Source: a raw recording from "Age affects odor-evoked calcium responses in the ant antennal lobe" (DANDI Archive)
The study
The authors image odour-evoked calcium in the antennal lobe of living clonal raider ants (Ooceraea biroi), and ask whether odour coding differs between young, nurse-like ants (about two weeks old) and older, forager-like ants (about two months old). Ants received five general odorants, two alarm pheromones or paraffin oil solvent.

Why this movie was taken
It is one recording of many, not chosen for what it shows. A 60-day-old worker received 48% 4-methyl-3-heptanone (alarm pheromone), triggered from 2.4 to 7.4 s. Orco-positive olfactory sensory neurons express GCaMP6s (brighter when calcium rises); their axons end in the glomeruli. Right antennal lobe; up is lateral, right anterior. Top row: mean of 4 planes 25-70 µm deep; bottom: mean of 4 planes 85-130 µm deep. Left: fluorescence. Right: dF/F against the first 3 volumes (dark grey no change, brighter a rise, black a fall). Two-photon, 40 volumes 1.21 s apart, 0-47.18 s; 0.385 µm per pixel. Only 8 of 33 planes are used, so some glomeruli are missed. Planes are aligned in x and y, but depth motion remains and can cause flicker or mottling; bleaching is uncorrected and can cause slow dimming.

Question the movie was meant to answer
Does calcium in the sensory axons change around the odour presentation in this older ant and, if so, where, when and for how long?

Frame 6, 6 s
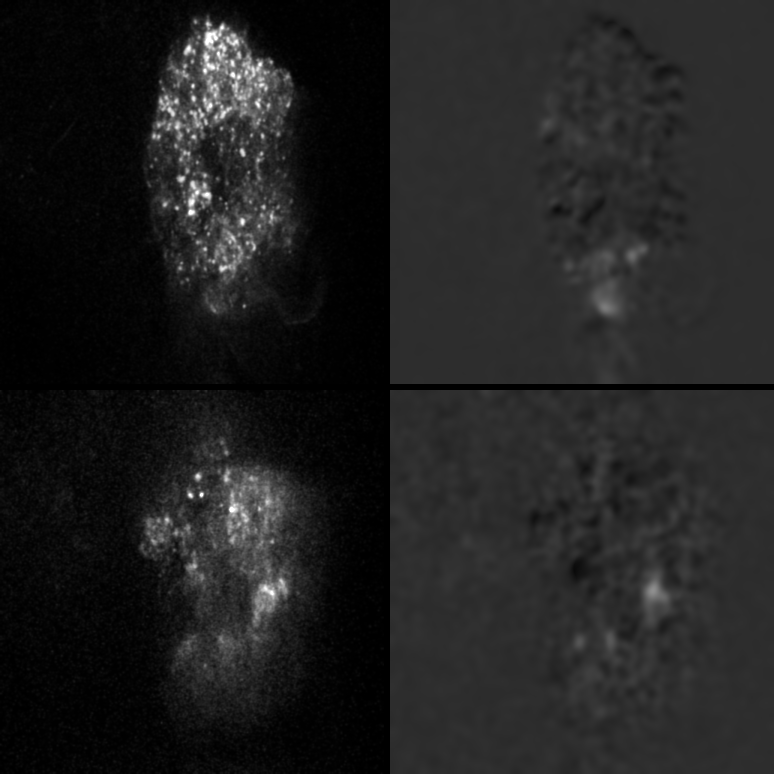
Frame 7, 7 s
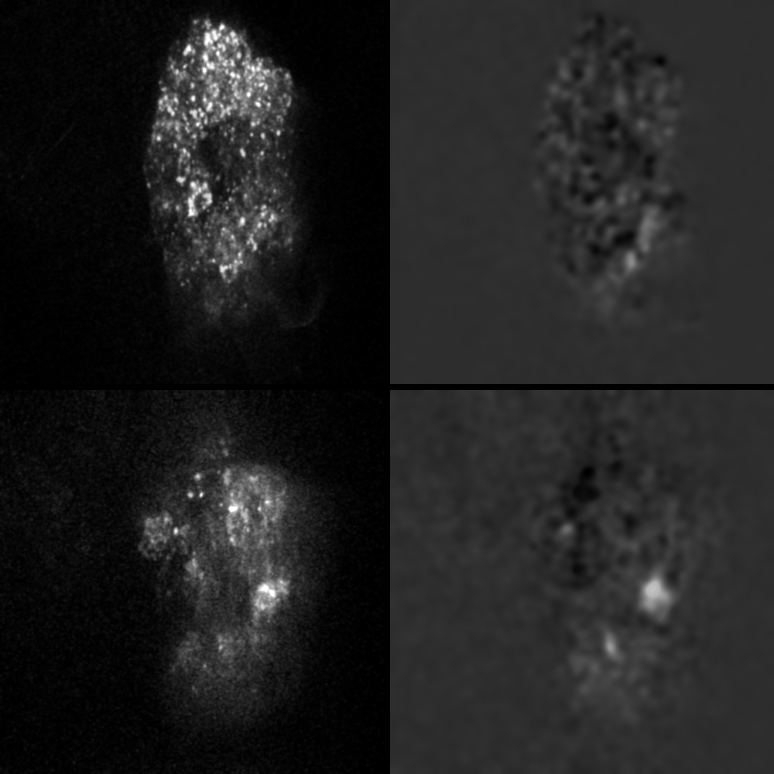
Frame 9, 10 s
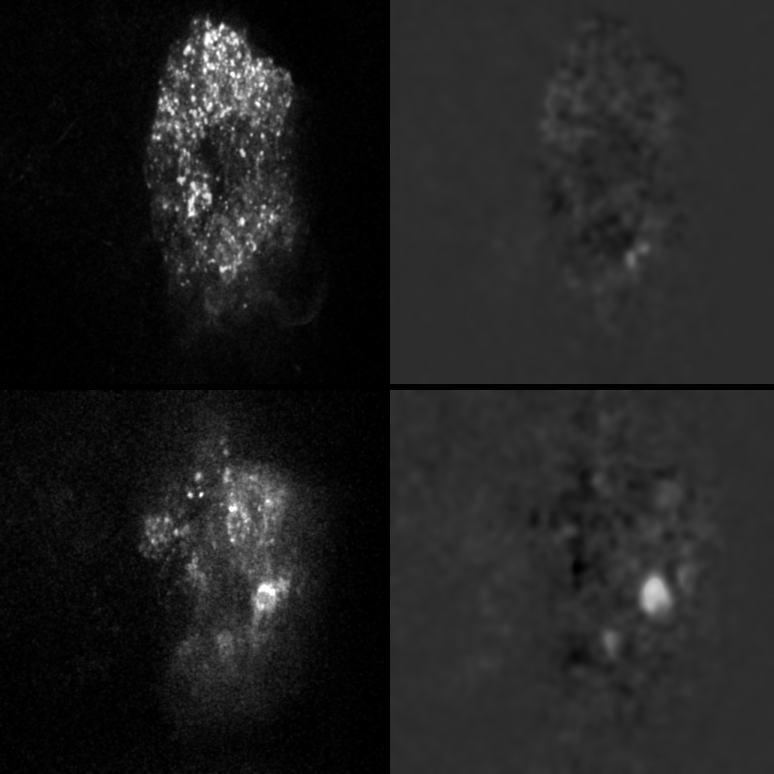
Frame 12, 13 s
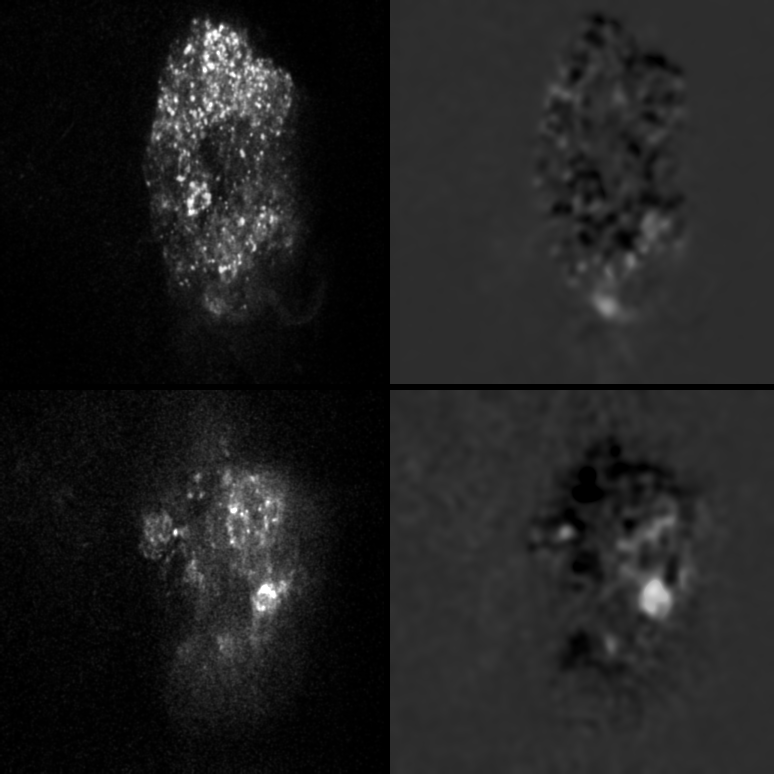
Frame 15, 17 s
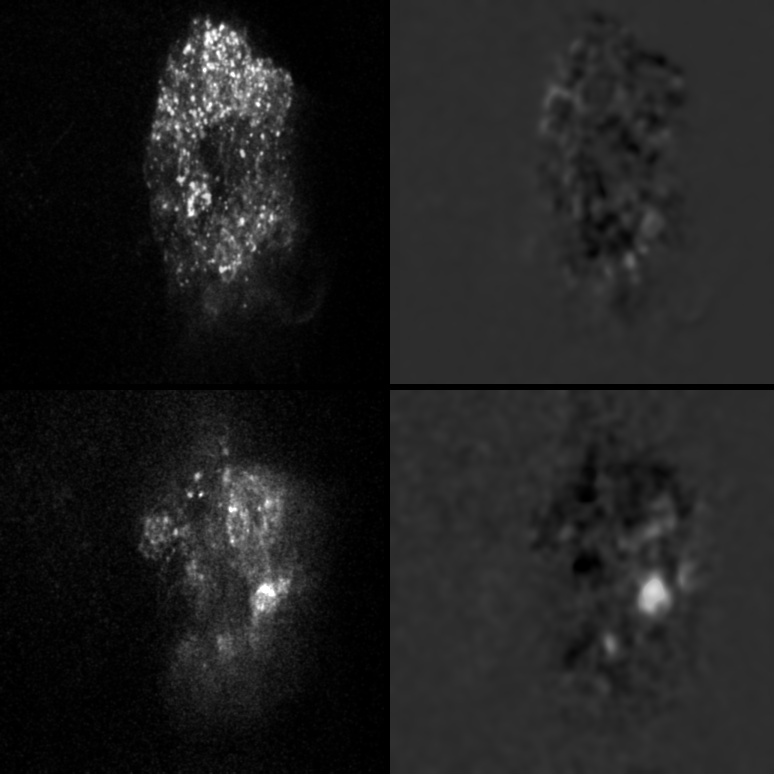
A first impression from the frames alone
One sensory site holds raised calcium almost 40 s after a 5 s alarm-pheromone command, with a long plateau and no full recovery. Seen: the clump is faint at 5 s, clear at 6 s and near its maximum by 10 s. It stays strong until about 24 s, then weakens but is still well above baseline at 47 s, in the same place through several lobe shifts. Earlier notes measured a plateau of about 85-98% and 63% at the end, a similar course in a second trial of this pheromone in this ant, and little response to ethanol. Established: GCaMP6s decay lasts at most a few seconds, so the indicator alone cannot explain this. Inference: lingering pheromone, a slow-closing receptor, slow calcium clearance or release from stores in the terminals could sustain it. A lasting after-signal in a single alarm-sensitive glomerulus could act as a peripheral memory of alarm. Two other older ants recovered by about 30-35 s, so individual persistence or odour clearance may vary.

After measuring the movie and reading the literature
One smell site stays active after alarm scent
In one older ant, in 2 of 2 trials, a single smell-input site kept more than half of its peak calcium signal about 40 seconds after a five-second alarm-scent command, but whether the scent itself had gone by then was not measured.

What was not tested comes first: no measurement of odour at the antenna exists in these files, so why the signal lasts is open.

In this 60-day-old clonal raider ant, a 5 s command of alarm pheromone raised calcium in one deep, anterior site of sensory terminals, in 2 of 2 trials. The rise began at 4.8 s, doubled the fluorescence by about 10 s, stayed nearly flat beyond 20 s and was still +67% at 47 s. Uncorrected, 66% of the peak remained in one trial and 59% in the other; a generous region lowers this to 61% and 49%, and normalising to the lobe gives 70% and 72%. The first reader's observation is real.

Could the processing make it? The panels average four planes, and depth motion is uncorrected. Neither would give an odour-locked rise twice, and removing lobe-wide drift components leaves the persistence. They do make the exact fraction uncertain. In the replicate, drift alone gives some other pixels end values as high as the site.

Other ants: by uncorrected traces, 0 of 2 other old ants persisted. After drift correction they kept 34% and 56%, and their sites may not be the same glomerulus. I therefore make no claim about individuals or age. Ethanol gave no rise at this site, but the site was already bright before that trial; depth mismatch explains this as well as carry-over does.

What sustains it? GCaMP6s decay alone is too fast (established). Some other sites in the same recordings fell within 13-27 s, while others were slow, and two of the fast ones rebounded with a depth shift. Unequal decay does not exclude lingering odour: a sensitive glomerulus near its ceiling would stay high while weaker ones drop out. I put that at about 55%, slow receptor shut-off at 30% and calcium stores or slow clearance at 10%. All three are inference.

The source paper very probably plots the response: its Figure 3 caption describes time series for PGb and other alarm glomeruli, and its area measure runs to frame 40. Its text discusses slow decline only for 3-hexanone. Identifying this site as PGb is my inference. The nearest paper opened, in Drosophila, already proposed minutes-long receptor after-responses as a memory trace; another reported 40-90 s terminal calcium after 5 s odours, and a third found that sensory-axon after-signals do not predict past odour identity. What is new is only the case: an ant, an alarm pheromone, one glomerulus. The deciding test is odour clearance at the antenna, with short pulses, in depth-tracked volumes.

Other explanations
1. Slow receptor shut-off or sustained firing (about 30%). For: some sites in the same recording fade sooner; Drosophila precedent, receptor- and odour-specific tonic firing for minutes after 0.5 s. Against: a slow odour tail with unequal sensitivities predicts the same; other slow sites exist.
2. Store release or slow calcium clearance in terminals (about 10%). For: Drosophila sensory terminals gave 40-90 s responses to 5 s odours, with a store-dependent component. Against: nothing here separates it from continued firing.
3. Depth drift, bleaching, saturation or four-plane averaging creating the plateau (under 5%). Averaging cannot give an onset-locked rise in two trials; drift removal, unsaturated pixels and several region sizes keep it. It can change the exact fraction left.
4. GCaMP6s decay alone (under 3%): too fast (established knowledge).
5. Unrelated spontaneous activity (under 2%): onset at 4.8 s in both trials.

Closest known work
Nearest: PMC4735300 (opened at matching passages): Drosophila Or42b neurons fire for minutes after a 0.5 s pulse, called a short-term memory trace from slow receptor termination. Same idea; differs in species, odour and in measuring spikes. What is left as new: an ant, an alarm pheromone, and calcium in one glomerulus, without the mechanism.
PMC11265976 (opened): same data and pheromone; plots time courses; does not discuss this persistence.
PMC3226658 (opened, first part): Drosophila sensory terminals, 5 s odour, calcium bioluminescence for about 40-90 s, store-dependent. Same compartment and time scale; different species, odours and spatial resolution.
PMC5960692 (opened at matching passages): Drosophila prolonged post-odour calcium in sensory axons, odour pulse checked by photoionisation; it did not predict past odour identity, which speaks against a peripheral memory.
Not opened: Montague et al. 2011 (PMC3116233) and the authors' 2023 paper (tried as PMC10334690, an id from memory) are not in the collection.

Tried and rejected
Saturation-made plateau: rejected. Lobe-wide drift as the cause: rejected for the 2 trials of this ant, but drift correction moves the other two ants from about 0 to 34% and 56%, so a firm difference between individuals is dropped. The correction also lowers the replicate and 3-hexanone peaks, so it is not exact. Ethanol site picked by its own maximum gave +31%; the same anatomical site gave no rise, so the first was a selection effect. Carry-over into the ethanol trial: not above depth mismatch. Equal decay at all responding sites: not supported, though slow ones exist. Trial order: only the main movie's session id was returned.

